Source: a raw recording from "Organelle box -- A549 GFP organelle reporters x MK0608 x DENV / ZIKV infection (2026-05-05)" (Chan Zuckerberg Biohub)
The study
Live A549 human lung adenocarcinoma cells carry one GFP organelle marker and one mCherry virus reporter per well. Wells combine MK-0608, an inhibitor of viral genome replication, or its solvent DMSO with no infection or the virus matching the reporter (dengue or Zika).

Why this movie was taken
It is one of 16 fields from well G2, uninfected with DMSO, the control for the Zika-infected and MK-0608 wells. Top left: GFP-G3BP1, a stress granule marker (maximum projection, which may not span the cells' whole depth). Top right: label-free phase, one plane, reconstructed from brightfield. Bottom left: mCherry pAL17, a Zika translocation sensor; from general knowledge, not the record, such sensors sit in the endoplasmic reticulum and enter the nucleus once cut by viral protease. Bottom right: merge, GFP green, mCherry magenta. Spinning-disk confocal, 0.353 µm per pixel, four frames at 0, 6, 12 and 18 h after the first. Cells can move, divide or detach unseen between frames. Fluorescence is reduced in size, with gamma 0.7 and fixed contrast; the brightest parts can saturate. Bleaching, drift and focus are uncorrected. Fields may overlap and are not independent replicates.

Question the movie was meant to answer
Without virus or drug, how do G3BP1, the sensor and the cells look over 18 h, and does anything change?

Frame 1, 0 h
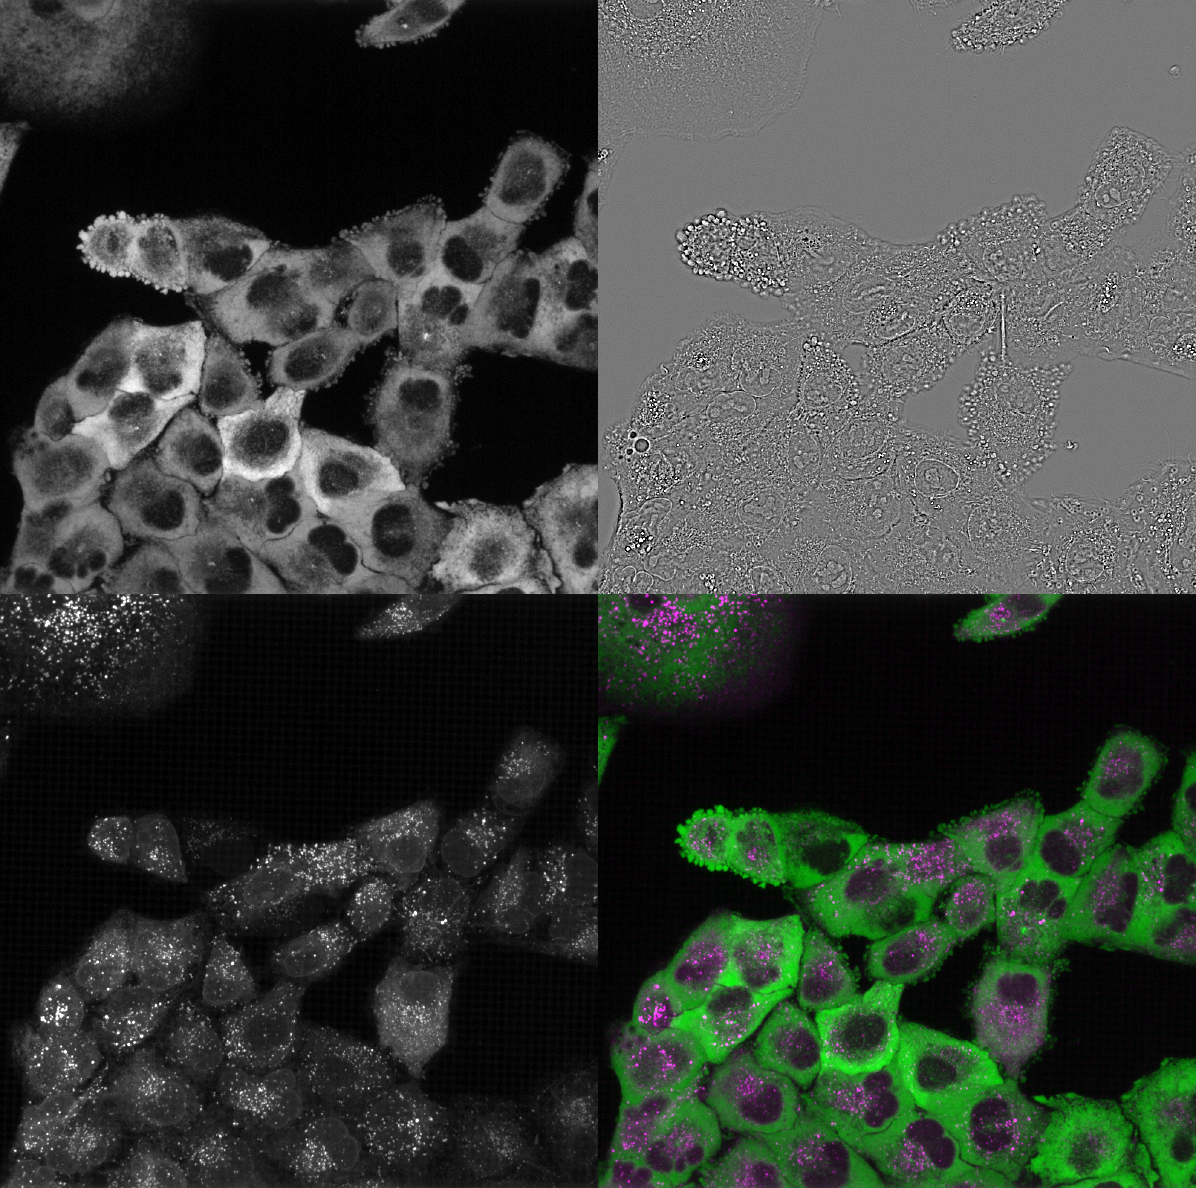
These A549 lung epithelial cells are growing as a cohesive island, and their translation machinery appears unstressed. G3BP1 is a cytosolic RNA-binding protein. When translation initiation stalls, mRNAs run off ribosomes and G3BP1 condenses with them into stress granules; otherwise it stays dispersed. Here GFP-G3BP1 fills the cytoplasm smoothly and leaves nuclei dark, with only an isolated bright speck in a few cells, so there is no widespread granule response. Its level differs between neighbours, probably through unequal reporter expression.

The Zika sensor should stay tethered to the endoplasmic reticulum until viral protease frees its mCherry to enter nuclei. Without virus, it gives a faint cytoplasmic haze, rims around some nuclei and many puncta, often beside the nucleus. No nucleus is clearly filled. The puncta are probably mCherry accumulating in lysosomes or aggregates, though no marker here tests that.

The cells are not uniform. Several nuclei are lobed or multiple, and one very large, flat cell lies apart, perhaps polyploid. Many free-edge cells carry small G3BP1-filled blebs, densest on a pair at the island's tip, suggesting local cortical weakness or stress, but not by itself death. The next 18 h will test whether this baseline holds without infection or drug.

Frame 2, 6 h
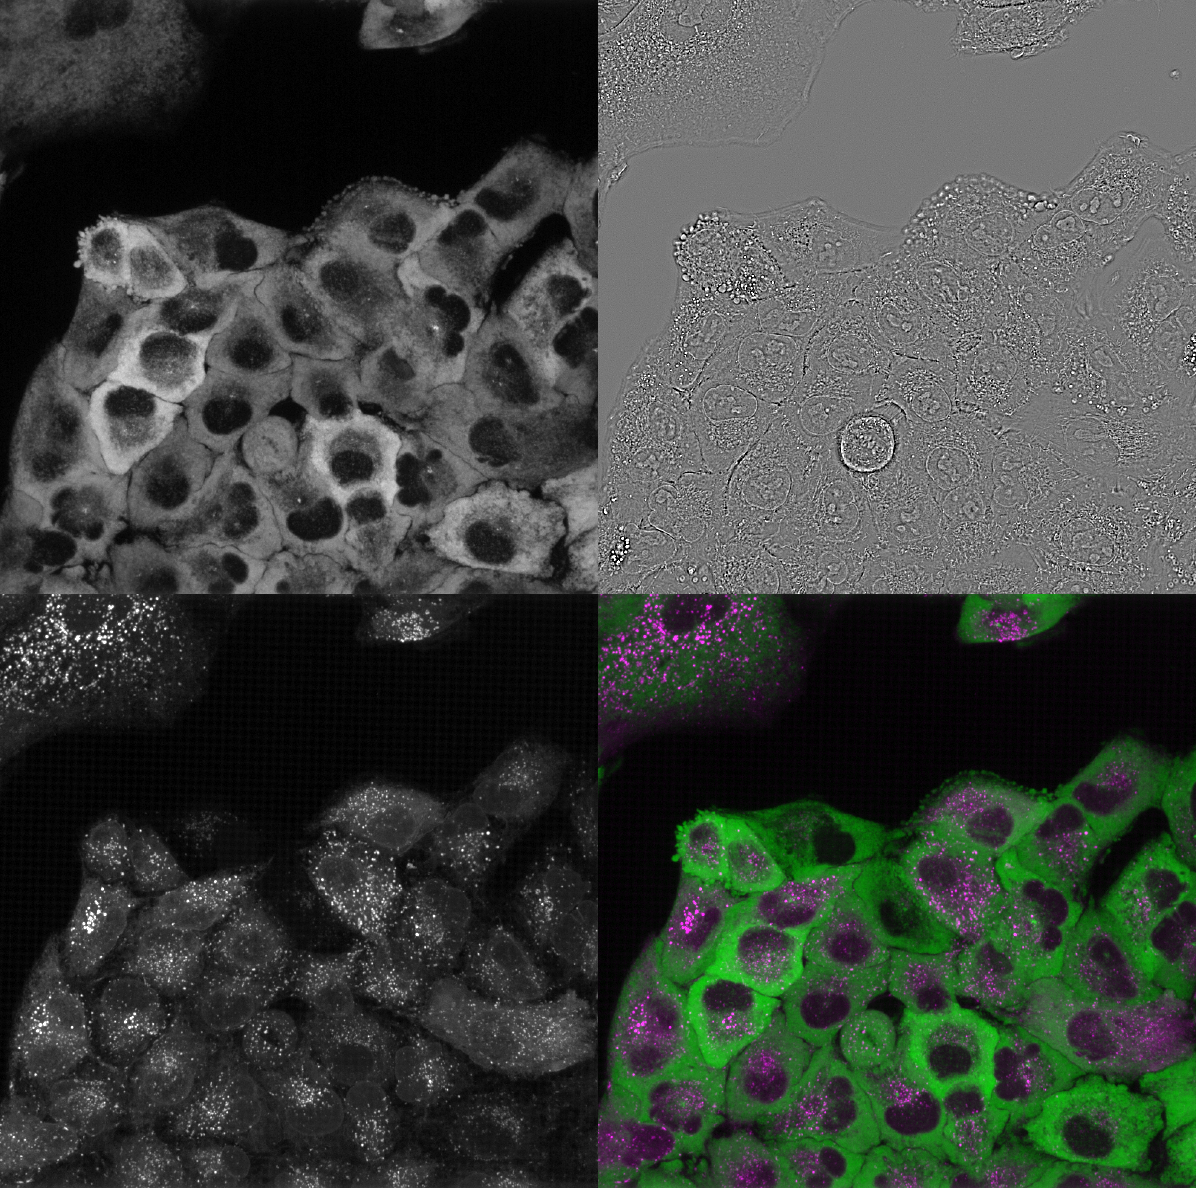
The island has closed into a nearly continuous sheet. The strand that ran above the main group has kept its place, and cells have filled the gaps around it down to slits, raising cell cover from roughly 58% to 69% of the field. Spreading and migration probably drove this, with cell-cell adhesions holding new contacts; division may also have contributed, but six hours is too long to trace every cell.

Blebbing has eased, even on some edges that remain free, perhaps as cells spread and regained cortical support. The heavily blebbed pair persists with fewer blebs, supporting the view that these did not mark imminent death.

One cell has rounded up with a bright phase rim and is in mitosis, probably metaphase. G3BP1 fills it except for a narrow bar across its middle, and the sensor leaves the same bar dark, as expected if the nuclear envelope has broken down and the chromosomes form a plate seen edge-on.

Elsewhere G3BP1 stays diffuse with isolated specks, showing no widespread stress granule response. The sensor remains punctate and hazy, and no nucleus is clearly filled. One hazy cell, probably the blebbing cell that stood in the open gap, has spread within the sheet.

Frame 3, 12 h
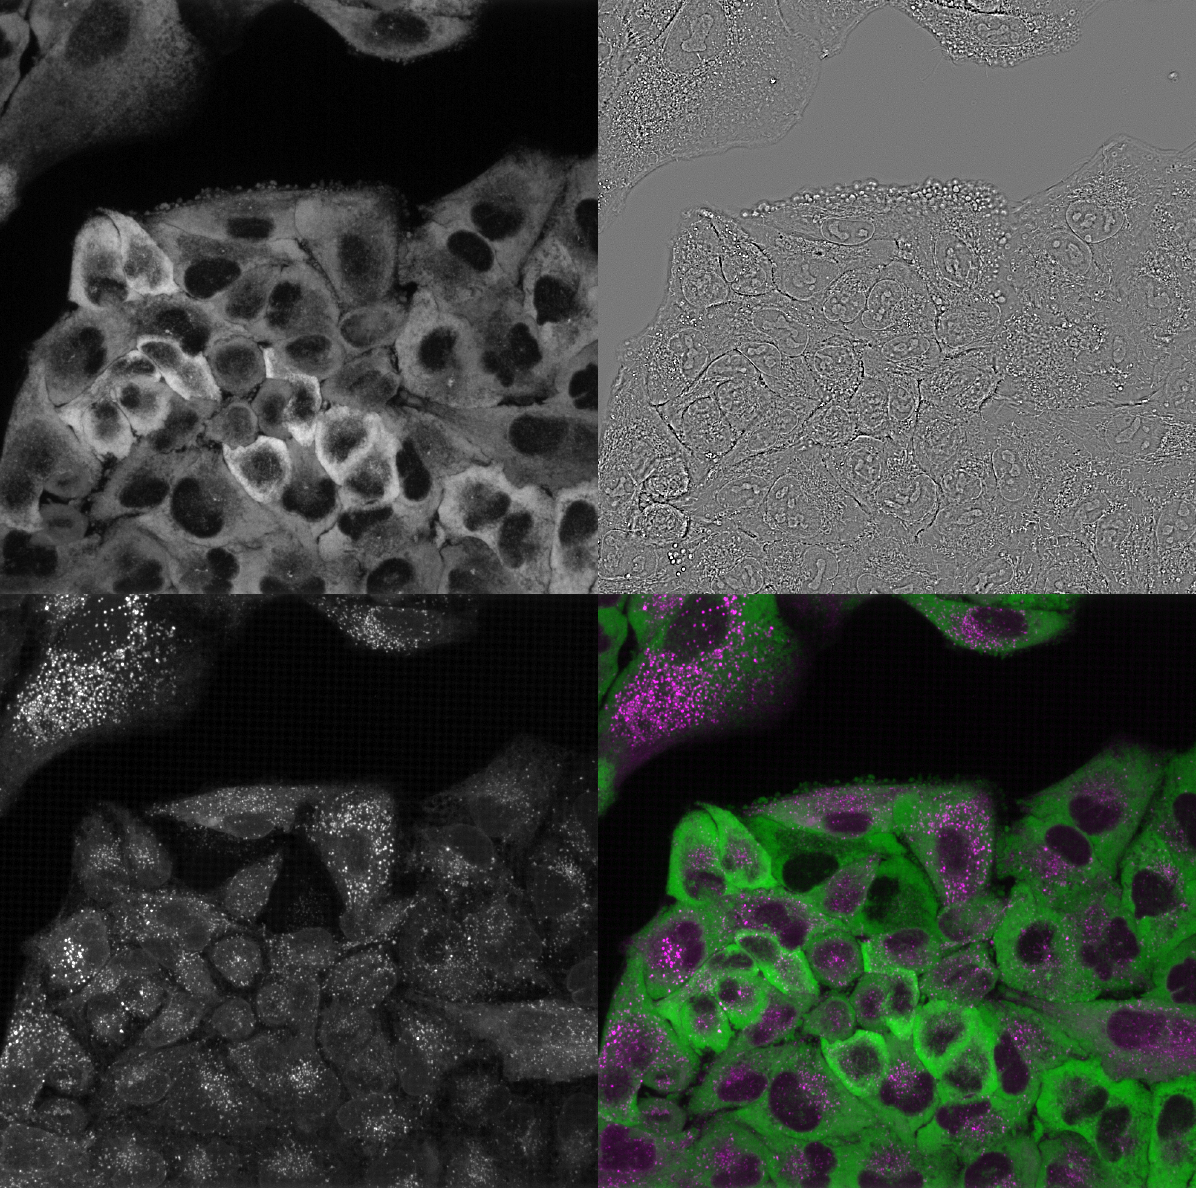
The sheet is proliferating, and its interior is becoming crowded with smaller cells. A compact, phase-bright pair at the lower left edge is caught dividing: each half holds a dark bar that excludes G3BP1, the two bars lying parallel about 14 µm apart, as in late anaphase or telophase. The rounded cell of 6 h is gone, with small interphase cells in its area, as expected after a completed division.

Where two G3BP1-bright cells stood near the left edge there are now about four compact ones, probably daughters that inherited the reporter. The single bright central cell has given way to at least four bright cells, more than one division can supply, so other bright cells must have moved in or raised their level.

The bright pair at the tip has smoothed its surface, showing that its blebbing was reversible. Beside it, blebs now line an edge that was smooth at 6 h. Sensor-rich cells now occupy that edge, in front of the smooth, sensor-poor cell that formed it before, so blebbing cells have probably moved along the border, rather than the smooth cell having begun to bleb. Meanwhile the slit on the right has closed.

G3BP1 stays diffuse apart from isolated specks. The sensor is still punctate and hazy, and remains very low in two neighbouring cells, as at 6 h; no nucleus is clearly filled, so neither growth nor crowding has visibly triggered either reporter.

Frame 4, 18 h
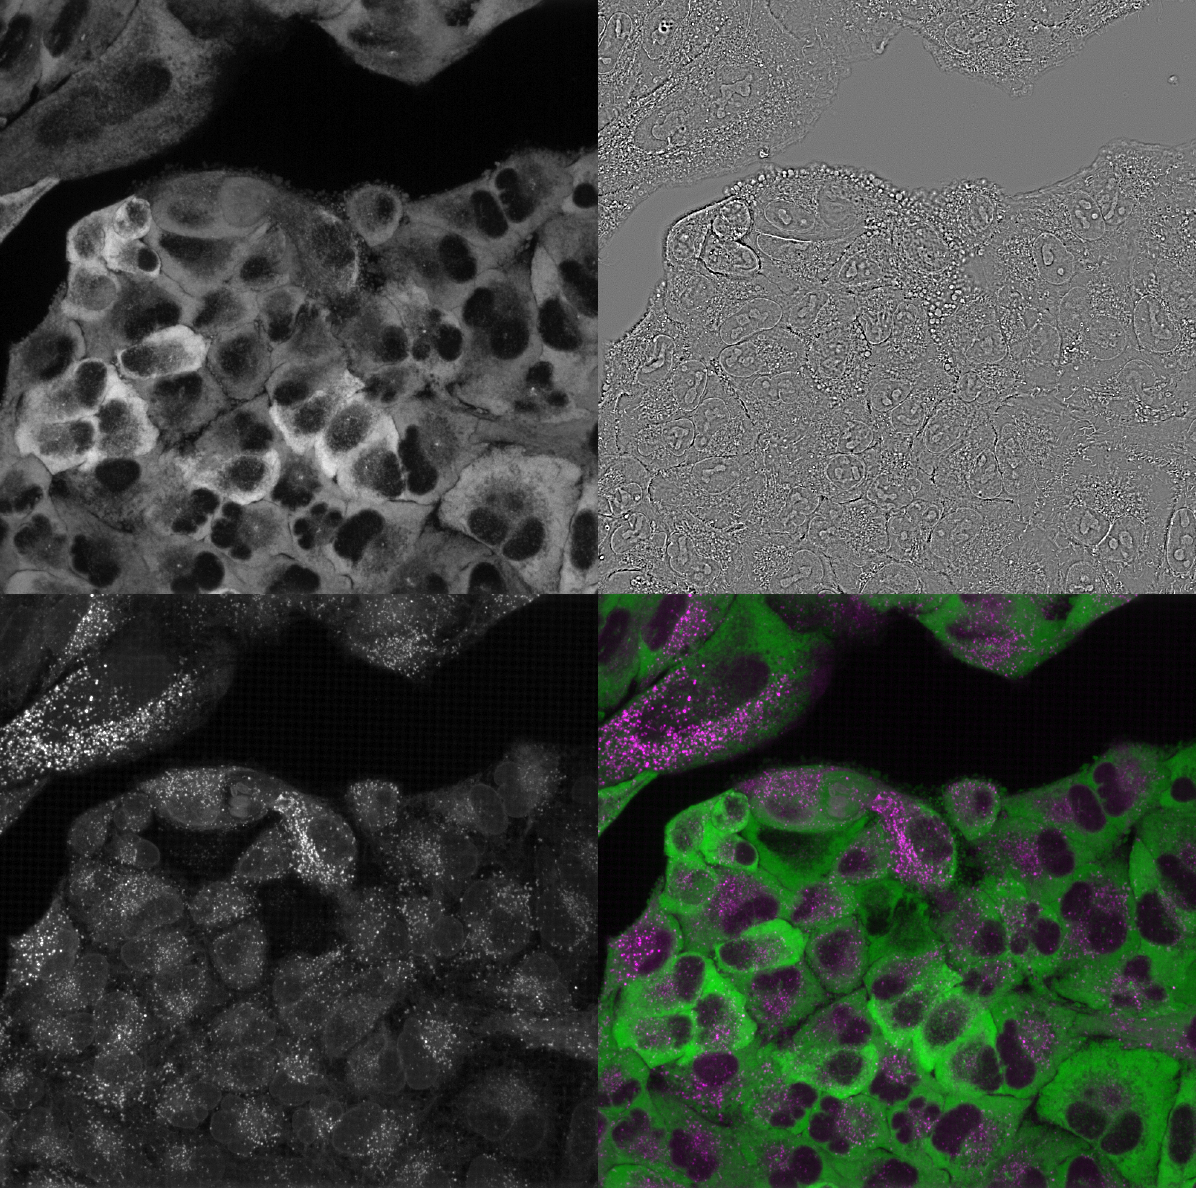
The sheet keeps filling in and is probably still dividing: the G3BP1-bright pair at the tip is now about four compact cells, most simply its daughters. The cells across the open gap have advanced toward the island, narrowing it to about 11 µm near the tip, and one has extended a pointed front. Blebs persist along the free edge without visible wholesale cell loss.

Nuclear irregularity continues without a clear rise in its share. Several cells near the bottom have multilobed nuclei, like those present since 0 h, and one right of centre has several small G3BP1-free bodies beside larger nuclei, probably micronuclei or small extra nuclei. The very large, flat cell across the gap now shows two big nuclei in one cytoplasm, which supports polyploidy; one may have lain outside the field before. Faulty chromosome segregation or failed cytokinesis could cause this, but no DNA marker tests it.

G3BP1 remains diffuse with rare specks, so no stress granule response appears at any of the four time points. The sensor stays punctate; one edge cell now gathers its puncta into a band beside the nucleus. A smooth, round body at that edge is filled with G3BP1, shows no clear nucleus and holds sensor in stacked, plate-like bands. The mitotic cells seen earlier excluded sensor from their chromosomes, so these bands are more likely folded or stacked membrane, perhaps endoplasmic reticulum, and are not evidence of sensor translocation. The uninfected baseline is therefore growing and heterogeneous, with neither reporter clearly activated.

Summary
A549 cells migrate, adhere and divide to fill open space. G3BP1 stays dispersed in the cytoplasm unless mRNAs released from polysomes condense with it into stress granules [PMC10824102]. The Zika sensor should stay on the endoplasmic reticulum until viral protease cuts it, as in a published reporter of this kind [PMC9640912].

At 0 h the cells formed a loose island with gaps and many blebbed free edges. By 6 h cells had filled most of the gap between the main group and a strand beside it, and one cell had rounded up in probable metaphase. By 12 h the interior was crowded with smaller cells, and a pair at the edge was in late anaphase or telophase. Some clusters of G3BP1-bright cells are probably sisters, but the central one is too large to come from the single bright cell seen there at 6 h. The heavily blebbed pair at the tip was smooth by then, and about four compact cells stood there at 18 h. Cells across the open gap advanced toward the island. Cell cover rose from roughly 58% to 79% of the field. Proliferation is the likeliest main cause of the crowding, but six-hour intervals hide most divisions and allow cells to have moved in. G3BP1 remained diffuse with rare specks, and the sensor remained hazy and punctate.

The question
The movie answers this partly. The cells clearly change: the sheet closes and crowds, and its free edge remodels. The reporters keep their basic pattern: all four frames show mostly diffuse G3BP1 without a widespread granule response, and a punctate, hazy sensor without clear nuclear filling (median nuclear signal about 0.9 of its surroundings throughout). In one Zika-infected field of this set, many nuclei fill and G3BP1 granules appear by 12 h, so this display can show both responses. The round edge body at 18 h, with sensor in stacked bands and no clear nucleus, remains ambiguous. Brief granule responses between frames would be missed, and uncorrected bleaching and focus limit intensity comparisons. This is one field; judging drug or Zika effects needs more fields from the matching wells.

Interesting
1. Lobed or multiple nuclei are present from 0 h, with probable micronuclei and a large binucleate cell at 18 h. Faulty mitosis or cytokinesis could produce them. The irregular shapes are clear; the cause is uncertain, and a rough outline measure found no clear rise in their share. A DNA dye, a lamin marker and imaging every few minutes would test this, with unmodified A549 cells checking for a reporter effect.

2. Blebs concentrate at free edges and can reverse: the tip pair lost them by 12 h. Blebs appeared on the edge beside it by 12 h, probably because sensor-rich blebbing cells took over that edge from a smooth one. Cell-to-cell differences in cortical tension or membrane attachment could explain this. I am confident of the pattern, not the mechanism. Imaging actin and myosin, mild myosin inhibition and a death dye would test it, with a lower light dose checking phototoxicity.

3. Sensor signal is very uneven: a cell beside the tip is very low from 0 h and two neighbours are by 6 h and stay so, while the large flat cell holds abundant puncta. Reporter loss or silencing, and lysosomal build-up, are plausible guesses; in other fusions mCherry can be cut free in lysosomes [PMC3931630]. Low cells could hide infection. Viral antigen staining would test that; lysosome and ER markers would identify the puncta and the stacked bands at 18 h.

